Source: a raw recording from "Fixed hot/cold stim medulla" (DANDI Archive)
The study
The authors image live larval zebrafish by two-photon microscopy while the water flowing past them is warmed and cooled, to ask how neurons of the medulla represent hot and cold.

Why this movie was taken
It is one of many. Optical planes through the hindbrain were recorded one after another, each during its own run of the same temperature sequence. This is plane index 4 of fish 91 (6 days post fertilisation, nac -/-; Elavl3-H2B:GCaMP6s), aimed at the medulla; neighbouring regions may be included. The indicator is in neuronal nuclei: each small spot is a nucleus, brighter when its neuron is active. One grey panel, 171 frames, 0-1068 s, each a 6.3 s average (15 raw frames), so faster events are blurred; pixels 0.893 µm. Approximate temperatures: 24.6 °C to 36 s; 20.2 at 82 s; 24.2 at 111-141 s; 28.8 at 171-198 s; about 32 at 225-311 s; 19.4 at 416 s, 18.3 at 500 s; about 24.5 at 546-627 s; about 31 at 667-735 s; 26.0 at 810 s, 24.4 at 870 s; about 19 at 925-972 s; 27.5 at 1012-1027 s; 25.5 at 1052 s; 28.1 at 1068 s. Lightly smoothed, fixed contrast, no motion or bleaching correction; focus can drift. Orientation may be rotated or mirrored. Not chosen for its content; may be uneventful.

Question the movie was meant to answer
Does the brightness of any nuclei change with water temperature, and if so where, when and in which direction?

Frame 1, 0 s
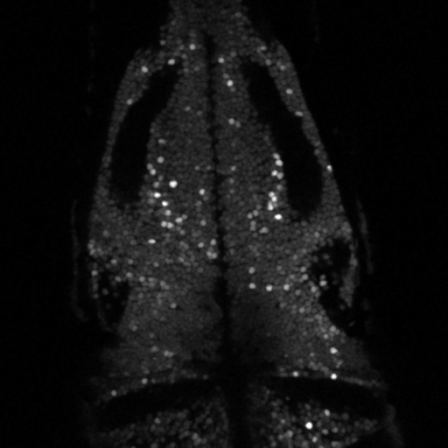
This is the hindbrain of a 6-day larval zebrafish, with the narrow medulla tapering toward the spinal cord and, probably, the cerebellum and the edge of the midbrain at the broad end. Neurons pack tightly on both sides of the midline. The paired long dark zones flanking the medulla are probably neuropil, where axons and dendrites meet and a nuclear indicator leaves little signal.

From other work in larval zebrafish, trigeminal and other somatosensory neurons detect skin temperature and send axons into the hindbrain, where circuits turn heating or cooling into changes in swimming. When a neuron fires, calcium enters and reaches the nucleus, so H2B:GCaMP6s brightens, then fades over seconds. Warming and cooling will test whether neurons follow absolute temperature, its rate of change, or only one direction.

The water is now near 24.6 °C, before the first cooling. Most neurons are dim, while a sparse set shines, notably in roughly mirrored clusters along the medial borders of the lateral neuropil, with others scattered rostrally. These cells may be tonically active at this temperature, firing spontaneously, or simply rich in indicator; one frame cannot separate these, so it serves as the baseline.

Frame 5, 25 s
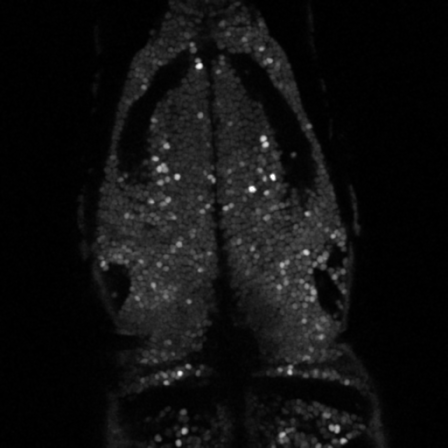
The neurons have had no thermal reason to change, because the water is still near 24.6 °C. Most of the apparent switching comes from focal drift: the lateral neuropil shortens, the dark gaps beside the rostral hindbrain change outline and the midline gap widens rostrally, all faster than tissue can remodel. Different neurons are therefore being sampled, quickly until about 13 s and more slowly afterwards. The 0 s frame cannot serve as a cell-by-cell baseline, as I had suggested; the later frames are safer.

Even so, bright neurons still flank the medial edges of the neuropil on both sides at the new depth, though fewer and in different positions. This population probably extends through depth; in other work, larval hindbrain neurons form longitudinal columns of related cells. Once the plane steadies, several nuclei, including a pair beside the neuropil and a bright neuron nearer the midline, stay bright from 13 to 25 s. That fits tonic firing or high indicator content, and still does not separate them.

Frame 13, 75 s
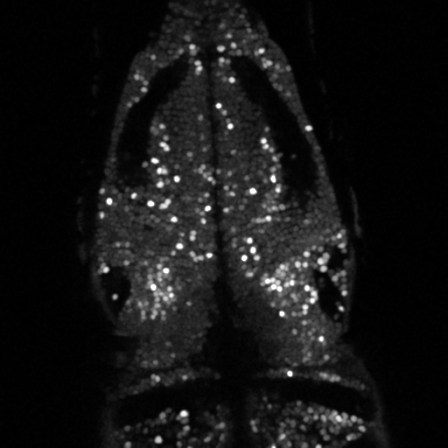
Cooling appears to recruit neurons in two stages. The first are two dense lateral groups in the rostral hindbrain, perhaps cerebellar granule cells or neighbouring hindbrain neurons. They brighten by 44 s, soon after the temperature starts to fall, more strongly on one side, and keep climbing to 69-75 s. The surrounding anatomy holds still, so this is mostly calcium entry rather than focal drift.

The second stage is broader. By 69 s, neurons in short files beside the midline light up, and by 75 s many more join along both sides of the medulla, its caudal end and outer margins. This late spread could reflect a colder threshold, relayed input, or arousal or attempted swimming. Many neurons flanking the neuropil also brighten, so indicator content alone cannot explain their signal.

The water is still cooling, and nuclear calcium lags firing, so absolute cold and rate of cooling remain inseparable. Rewarming will help separate them.

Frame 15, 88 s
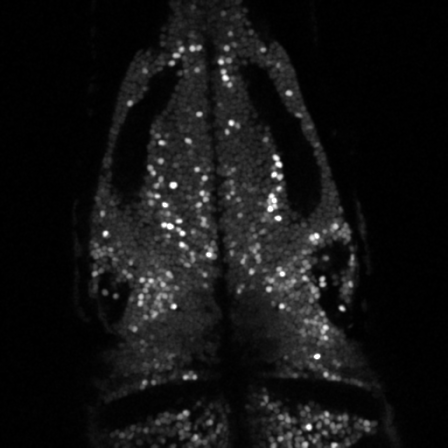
The cold-associated activity in the rostral lateral groups may be starting to fade as the water turns from its coldest point, near 20.2 °C at 82 s, toward rewarming. Both groups are still bright at 82 s. By 88 s they are dimmer, especially on the side that led the response, though densely packed nuclei remain there. If real, a fall this early would suit neurons driven partly by cooling rate, or adapting to cold, better than ones simply tracking absolute cold.

The optical plane shifts at the same time, however: both lateral neuropils lengthen and sharpen, the rostral cavities change outline and more midbrain nuclei come into view. The new bright file along one neuropil edge, the oblique file across the midline and the loss of a bright paramedian cluster may therefore be different cells rather than switching. Their cause could be thermal drift or fish movement. Cold-OFF or rewarming-ON responses cannot yet be assigned cell by cell; a steadier plane at 111-141 s would test whether the lateral groups really fall silent.

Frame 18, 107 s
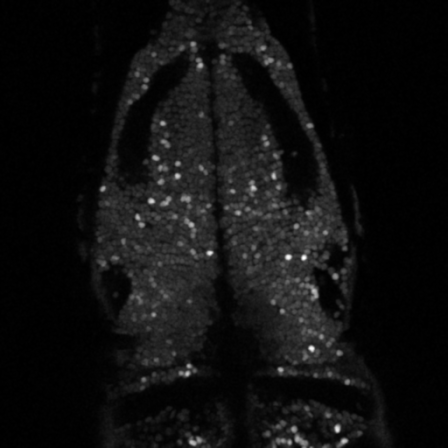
The cold-recruited neurons are winding down as the water rewarms. Between 88 and 94 s the anatomy barely moves, yet the same nuclei in both rostral lateral groups dim together, as do the oblique file and much of the medulla. This supports the fade suspected at 88 s as a real fall in calcium. The water is probably still near 22 °C at 94 s, below where these groups first lit, so an early fall favours sensitivity to cooling rate, or adaptation, over absolute cold. Slow nuclear calcium decay could also hide an even earlier stop in firing.

The neurons along one neuropil edge fade less by 94 s, so the decline is uneven. From 101 to 107 s the plane shifts again and the neuropils shorten, so the file's later loss is uninterpretable. A paramedian neuron stays bright throughout, probably from tonic firing or high indicator. Two neurons medial to one rostral cavity brighten at 107 s: possible rewarming-ON cells, though focus could explain them.

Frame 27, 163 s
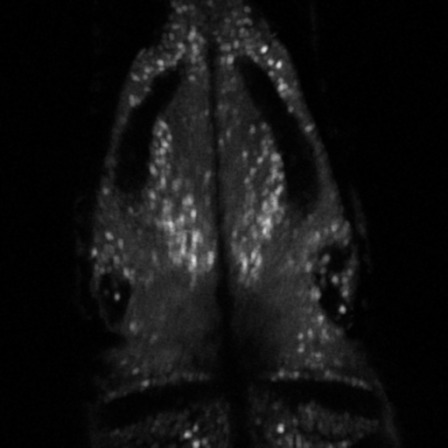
Warming appears to recruit a broad, bilateral population of medullary neurons. At 144 s, just after warming should have begun from about 24.2 °C, few are active; by 151 s dozens brighten beside both neuropils and in paramedian bands ending at a sharp rostral border. The plane moves only a little between these frames, and it matches 25 and 113 s even better, so this is calcium entry, not a change of plane. At 157 s the plane has shifted, but nuclei are sharp and the bands are just as broad. By 163 s they are smeared along the body axis, probably because the fish moved, so single cells cannot be followed. Heat, warming rate, or the swimming they trigger could drive this.

A similar but smaller and more lateral burst occurs at 113 s, as rewarming ends, with sharp nuclei, and is gone at 144 s in nearly the same plane. Steady 24 °C therefore does not sustain it; it could reflect warming rate or spontaneous swimming. The two possible rewarming-ON neurons from 107 s have already faded by 113 s, weakening that idea. The rostral lateral groups are dim at 144 s, supporting their cooling-linked activation, while 126-138 s samples another depth.

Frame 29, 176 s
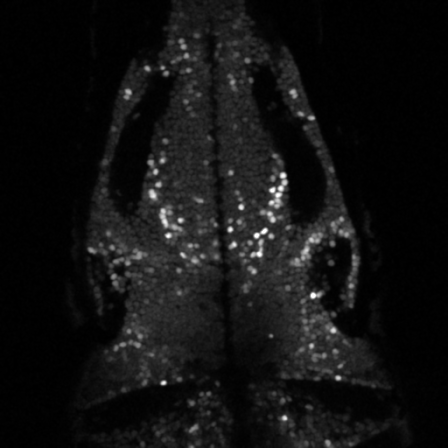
Medullary neurons stay active on both sides as the water levels off near 28.8 °C. Once the motion blur clears at 170 s, the broad bands resolve into separate bright nuclei along the medial edges of the neuropil and in paramedian clusters near the rostral border. There are about as many as at 151-157 s, so the bands at 163 s really were that broad and the blur only hid their cells. Neurons elsewhere in the medulla remain mostly dim, so warming engages a subset rather than all of them.

The bands look thinner by 176 s, but the neuropils have lengthened and the rostral cavities have enlarged, so a new depth is being sampled and the loss of individual neurons cannot be read as adaptation. The curved row of bright nuclei beside one rostral cavity is equally ambiguous.

Persistent activity fits a response to warmth, but the plateau has only begun and slow nuclear calcium could outlast firing driven by warming rate or swimming. Steady water until 198 s offers a better test.

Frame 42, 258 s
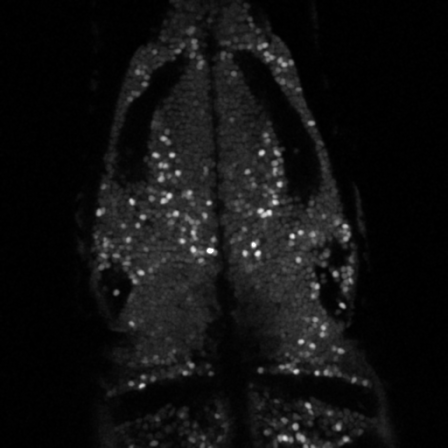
Medullary neurons engaged by the first warming step stay active, and the second step adds little to them. At 214 s, as the water climbs from 28.8 toward 32 °C, neurons glow broadly on both sides of the midline up to the same rostral border, but motion smears the nuclei. The paramedian part fades somewhat by 226-232 s; counted across the medulla, bright neurons are about as many at 188, 214 and 232 s, in roughly similar planes. Any surge is therefore modest beside the first one, when the number more than doubled within one frame, although the rise in temperature is comparable. Saturation of the response, adaptation or a movement-linked component could explain this.

A sparse set persists. The optical plane revisits similar depths, so 176, 188 and 201 s can be compared with 232, 245 and 258 s. Many neurons along the neuropil's medial edges and a bright cell beside the midline recur, with no clear overall gain from the extra heat. They may be saturated or tonically active. The curved row beside one rostral cavity also reappears with depth, explaining much of its switching, but looks brighter at 232 and 245 s, a possible heat-linked increase. At 258 s a few more lateral neurons are bright than at 201 s, though imperfect plane matching could contribute.

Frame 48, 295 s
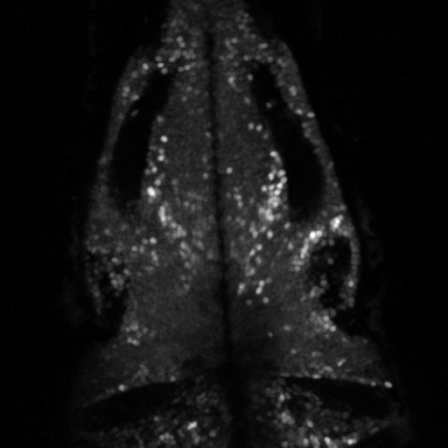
Sparse medullary neurons remain active in steady water near 32 °C. The plane wavers at 264 s, but 258 and 283 s are nearly matched: many of the same nuclei stay bright along the medial neuropil edges and in paramedian clusters, including the bright cell beside the midline. Sustained heat drive or tonic firing could explain this. Lateral neurons next to one rostral cavity gain a few bright neighbours by 276-283 s, and neurons along both caudal outer margins brighten modestly over the same time, more on one side; small focal changes could contribute.

At 289 s paramedian neurons on both sides appear brighter near the rostral border, while nuclei smear along the body axis, resembling the earlier warming bursts. With no ongoing warming in the approximate temperature record, swimming or arousal, perhaps made more likely by heat, probably contributes. The increase is only a fraction of that at 151 s, however, so it does not replace warming as the main driver of the larger burst.

By 295 s the cavities and neuropils have changed outline, probably because the fish moved, so the dense neuropil-edge group and bright curved row cannot be called newly activated.

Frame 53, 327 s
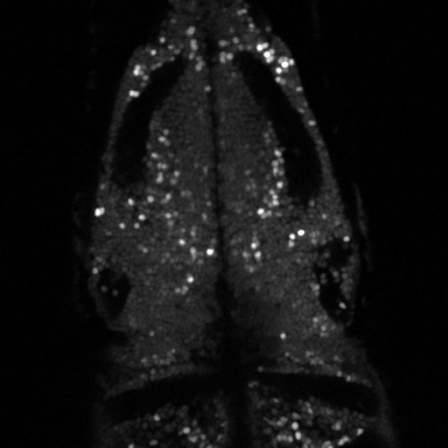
Cooling is probably only beginning, and caudal medullary neurons are the first candidates for a response. Between 314 and 320 s, small groups beside the caudal ends of both neuropils begin to brighten, and by 327 s they are intense, more so on one side. The plane changes from 320 s, but at 327 s it returns almost exactly to that of 283 s, where the same margins were only moderately bright, by roughly a third to a half less over background. The rise is therefore real, on top of some activity in steady heat. They could signal the end of heating, cooling rate or movement. The rostral lateral groups, which lit early in the first cooling, are no brighter than at 283 s; they may need colder water.

Before that, the anatomy nearly matches from 295 to 314 s. Neurons along the medial neuropil edges stay bright, while the curved row beside one rostral cavity dims. I had treated that row as uninterpretable at 295 s; its fade suggests part of its brightness was transient calcium, perhaps left from the 289 s burst, since the water was still near 32 °C for most of this decline.

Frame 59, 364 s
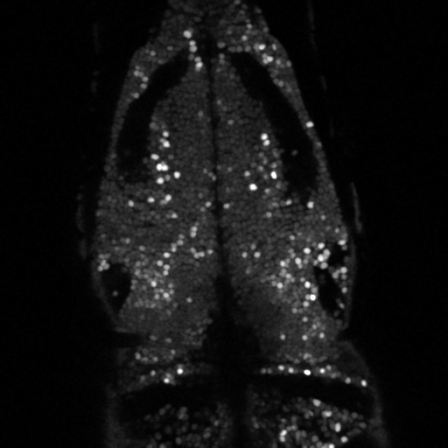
Cooling is again recruiting the rostral lateral groups. Because the plane is nearly steady from 339 s, this is calcium entry. A few neurons beside one rostral cavity brighten by 346-352 s, that side fills in by 358 s, and the opposite group follows, leaving dozens active on both sides by 364 s. A row along the border with the midbrain also strengthens. The repeat makes chance swimming a less likely cause.

These groups stayed quiet well into this cooling, yet lit almost at once when the first began from 24.6 °C. The delay suggests that falling temperature alone is not enough: neurons may also need water near the mid-20s, or recovery from heat. The exact temperature here is uncertain.

The caudal neurons flagged at 327 s stay bright through 352 s, then dim by 364 s, fitting a transient early-cooling or heat-offset response. A lateral bright cell also fades, while several medial neuropil-edge neurons gradually brighten, so cooling appears to redistribute activity.

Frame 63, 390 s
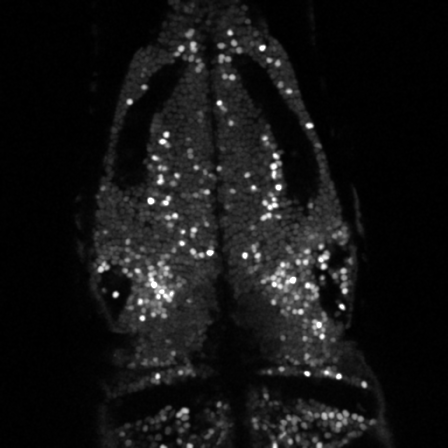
Cooling is now recruiting neurons well beyond the rostral lateral groups. Those groups gain brighter and more numerous neurons on both sides through 390 s. From 371 s a file along one neuropil's medial edge and a cluster just rostral to it also light up, and are strong by 377-383 s. Paramedian neurons on both sides brighten too, some steadily, while one in the oblique file peaks around 377-383 s and then fades. More caudal neurons near the midline join in.

The medullary outlines are nearly matched from 377 s, so much of this is calcium entry, though slight drift may contribute earlier and in the midbrain. Lateral groups first, then medial neurons, repeats the order of the first cooling. It suggests colder thresholds or relayed input, and the lack of smearing argues against a swimming burst. Recurrence of a neuropil-edge file and an oblique file makes those seen at 88 s more likely to have been cold-linked than I allowed.

Meanwhile, several cells bright at 364 s dim, including one medial to the neuropil and one at its rostral end: possible heat-linked or early-cooling neurons. Temperature is still falling, so cold and cooling rate remain inseparable.

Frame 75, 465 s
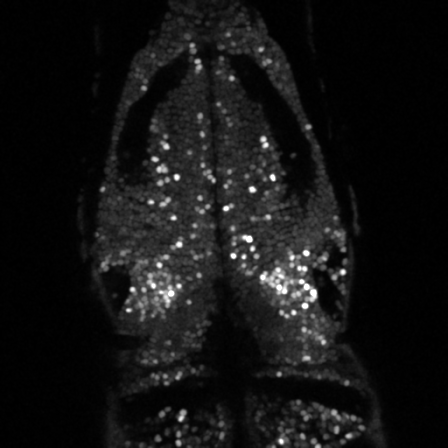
The rostral lateral groups keep firing as cooling slows, which points to a sustained cold signal. The water reaches 19.4 °C at 416 s and then loses only about another degree by 500 s, yet both groups are still dense with bright nuclei at 440 s in a closely matched plane, too long for slow calcium decay alone to explain easily. My earlier preference for cooling rate or adaptation over absolute cold now looks too strong; these groups probably combine both, or mix different cell types.

Other neurons behave more transiently. The neuropil-edge file and the cluster just rostral to it peak around 402-415 s, then dim by 440 s while the anatomy holds, as expected from sensitivity to cooling rate or from adaptation. On the same side, the paramedian cluster instead gains bright members from 415 to 440 s, suggesting a colder threshold or slow integration.

From 452 s the neuropils and cavities change outline, so the file's disappearance and the dimmer lateral group on the other side at 465 s may reflect depth.

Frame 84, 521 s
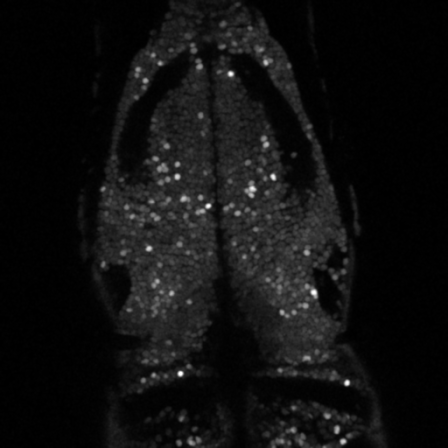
Rewarming shuts off the cold-active neurons quickly. Both rostral lateral groups stay active through 503 s, near the coldest point, with only gradual dimming, clearest on the stronger side. They then fall sharply by 515 s and leave few bright members by 521 s. The plane is well matched, so this is falling calcium. The paramedian cluster fades alongside them, and cells beside the midline also dim.

The water is probably still only about 21 °C at 521 s, colder than when these groups first switched on at 44 s. Absolute cold alone therefore cannot set their output. Rewarming may remove excitation from cold sensors or actively inhibit these neurons, on top of a sustained cold drive.

A different set switches on by 515-521 s: a transverse band of medullary neurons on both sides, including one beside the midline, and close neighbours of a bright cell medial to the neuropil. These are the clearest rewarming-ON candidates so far. Several medial neuropil-edge neurons persist through the switch, though dimmer, suggesting mixed or tonic drive.

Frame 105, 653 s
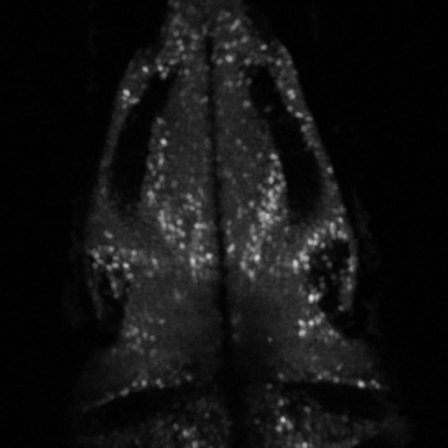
Rewarming sets off a brief, lateral wave of medullary activity that dies away once the water settles. Neurons caudal to the cavities brighten from about 528 s, are most intense on both sides at 547 s, just as the water reaches 24 °C, and have largely faded by 565 s; from 553 to 591 s the plane is steady and most of the medulla is quiet. The plane did shift from 540 to 553 s, but by 616 s it is back near its 540 s position and the lateral cluster is absent on one side, less clearly on the other. The wave resembles the burst at 113 s, also late in rewarming, so warming rate looks a better driver than temperature itself. The rostral lateral groups stay dim, as expected without cooling.

Steady water does not mean silence. At 603 s nuclei smear along the body axis, so the fish probably moved, and by 609 s paramedian neurons, including a file beside the midline, are bright. Movement or arousal explains this better than temperature, although the plane also shifts a little.

As heating resumes, the medulla changes little until 641 s, near 27 °C. Dense bilateral bands then reappear at 647 s, smeared and ending at the familiar rostral border, before the large focal shift seen at 653 s, so calcium entry began them and movement accompanied it. At 653 s the bands persist, but single cells cannot be matched to earlier frames. Neurons beside both cavities are already brighter at 628 s, probably too early to credit to heat alone.

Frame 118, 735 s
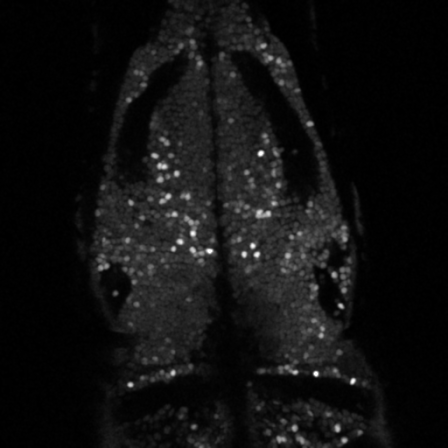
Sparse medullary neurons stay active through the second heat plateau, near 31 °C. The plane at 710 s roughly matches 653 s, and both neuropil-edge populations are still bright there, with a similar number of separate nuclei. So the dense bands at 653 s contained a persistently active set. Lasting activity for about a minute fits sustained heat drive or tonic firing better than warming rate alone.

Shorter changes ride on top, but they are hard to read. The fish seems to move repeatedly, because nuclei are smeared along the body axis in most frames from 647 to 679 s and again at 691-697 s. The neuropil-edge neurons on one side brighten between 666 and 678 s, while smearing eases and the plane shifts, so only part of this is likely to be calcium. At 691 s neurons flanking the midline glow slightly more up to the usual rostral border. The water is steady, so swimming or arousal probably contributes, but the rise is far smaller than at 647 s.

The plane then moves to another depth. From 722 to 735 s it holds, and a paramedian trio and a cell beside the midline stay bright, while one neuron medial to the neuropil switches on without a temperature step, probably spontaneously.

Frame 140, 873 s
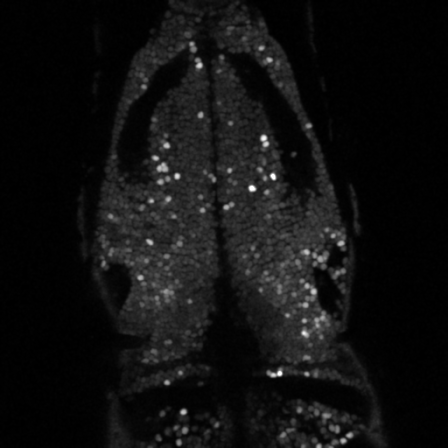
Cooling from heat again moves activity through the medulla in sequence. By 760 s, neurons along both caudal outer margins brighten, then mostly fade by 804-829 s. This resembles the transient at 327 s and strengthens it as a heat-offset or early-cooling response rather than just a change of depth. The rostral lateral groups follow, first on one side at 779 s and on both by 804 s, when the water is probably near 26 °C, so they need neither 20 °C water nor a start from the mid-20s. They dim by 829-848 s, while the water is colder but probably cooling more slowly, which again points to cooling rate or adaptation.

Most of the paramedian cells bright in heat, including two of the trio, are dim at 829 s in a plane close to 735 s, so heat or the arousal it brings may have sustained them. Many neuropil-edge neurons persist and are probably tonic.

At 873 s the rostral lateral groups brighten again, more on one side, perhaps as the next cooling starts, though the plane has also shifted since 848 s.

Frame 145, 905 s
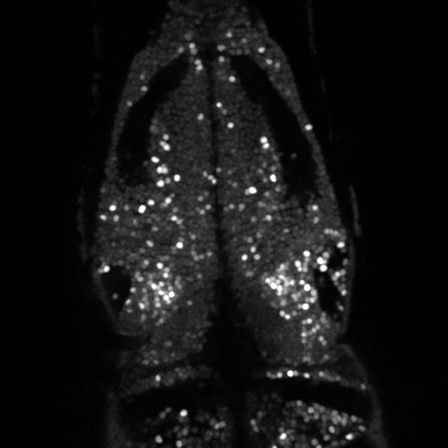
Cooling from about 24.4 °C recruits the rostral lateral groups again, in a nearly steady plane, so this is calcium entry and the tentative onset at 873 s was real. Neurons medial to both cavities brighten progressively from 880 s; by 905 s each side holds dozens of bright nuclei, more on the side that dominated before. This gradual climb fits growing cold drive plus slow nuclear calcium.

A wider second stage follows. A paramedian cluster strengthens by 898 s, then at 905 s neurons light up together along one outer margin, beside the midline and toward the caudal medulla. The lag of roughly 25 s resembles the first cooling, favouring a colder threshold or relayed input; nuclei stay sharp, so vigorous swimming is less likely, though arousal remains possible.

Not every neuron joins. A pair beside the midline fades between 873 and 892 s, a cold-suppressed candidate, and some of the rostralmost lateral neurons bright at 873 s dim slightly. Many neuropil-edge neurons stay active, some brighter.

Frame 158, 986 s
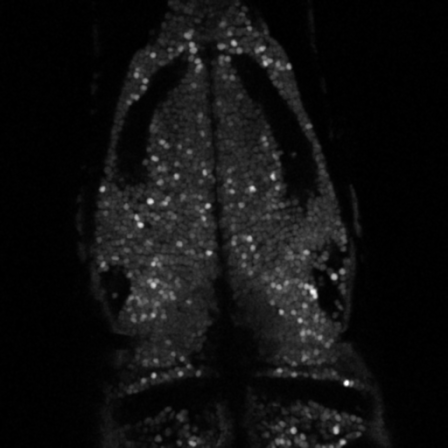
Cold drive is sustained in some neurons and transient in others, and rewarming then turns most of them down together. The rostral lateral groups strengthen until about 930 s and dim only partly through 974 s, although the water has sat near 19 °C for most of that time. A paramedian cluster keeps recruiting members to 930 s and holds. Neurons near the caudal outer margin on one side and at the rostral end of the opposite neuropil instead fade by 961 s, fitting adaptation or cooling-rate sensitivity.

Between 974 and 986 s these populations fall sharply with the anatomy closely matched, as at 503-515 s. The water is probably still only about 22 °C, so warming may remove excitation or add inhibition. Many neuropil-edge neurons dim too, so "probably tonic" at 873 s was too simple: some carry a cold-sensitive component.

Meanwhile, neurons along both caudal outer margins brighten from 974 s, as do a few lateral medullary cells by 986 s: possible rewarming-ON neurons.

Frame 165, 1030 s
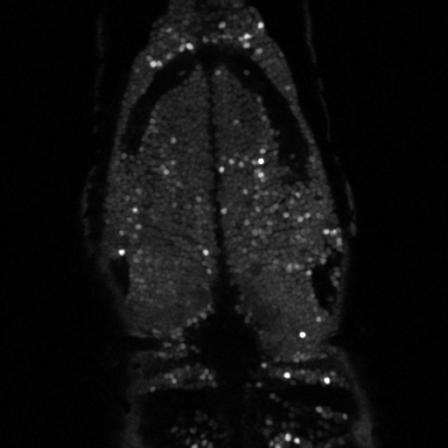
Rewarming moves activity from the cold-driven groups to a warming-linked medullary population. The rostral lateral groups keep fading and are largely quiet by 999-1005 s, apart from a few bright cells on the stronger side. Meanwhile neurons beside the neuropils and in a bilateral transverse band brighten at 993 s and peak at 999 s, strongest laterally on one side and still ending at the familiar rostral border. The caudal outer margins peak with them, strengthening the rewarming-ON reading from 986 s. Nuclei stay sharp in a closely matched plane, so this is calcium entry; unlike the smeared bursts, it need not involve vigorous swimming, though arousal remains possible.

The band is already weaker at 1005 s, probably while the water is still warming toward 27.5 °C, so warming rate or adaptation explains it better than absolute heat. By 1018 s, and further by 1030 s, the neuropils and rostral cavities are redrawn, so depth contributes to the later quiet. The bright row between midline and neuropil edge at 1024-1030 s may likewise be newly sampled cells.

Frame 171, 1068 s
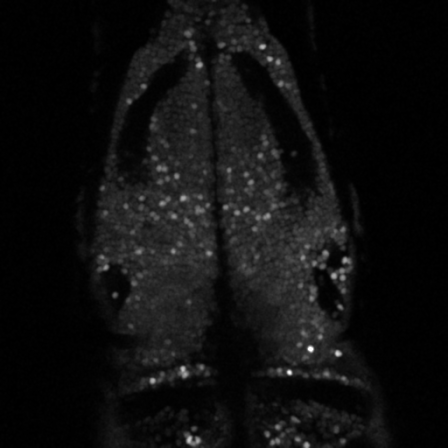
A brief, shallow cooling is enough to recruit some of the rostral lateral neurons weakly. As the water slips from about 27.5 toward 25.5 °C, they brighten on both sides by 1043 s and reach a peak at 1049 s, with roughly twice as many active nuclei as at 1037 s; a row along the midbrain border strengthens too. The plane barely moves from 1037 to 1049 s and resembles 553-565 s, when the same groups were dim, so this is calcium entry. It is far fainter than in deep cooling, partly perhaps because a different depth is sampled. The water never falls below the 24.6 °C baseline, so falling temperature can drive these neurons without absolute cold. This further weakens my 364 s suggestion that they need mid-20s water.

They dim by 1055 s, as warming probably resumes, but the plane moves in the same interval, so this fall is less certain than the rise. The dip in an isolated cell near the midbrain is equally ambiguous.

By 1062-1068 s, sharp nuclei brighten in a bilateral medullary band, again ending at the rostral border. This matches the warming-linked population, but the redrawn neuropils and cavities show that a new depth contributes.

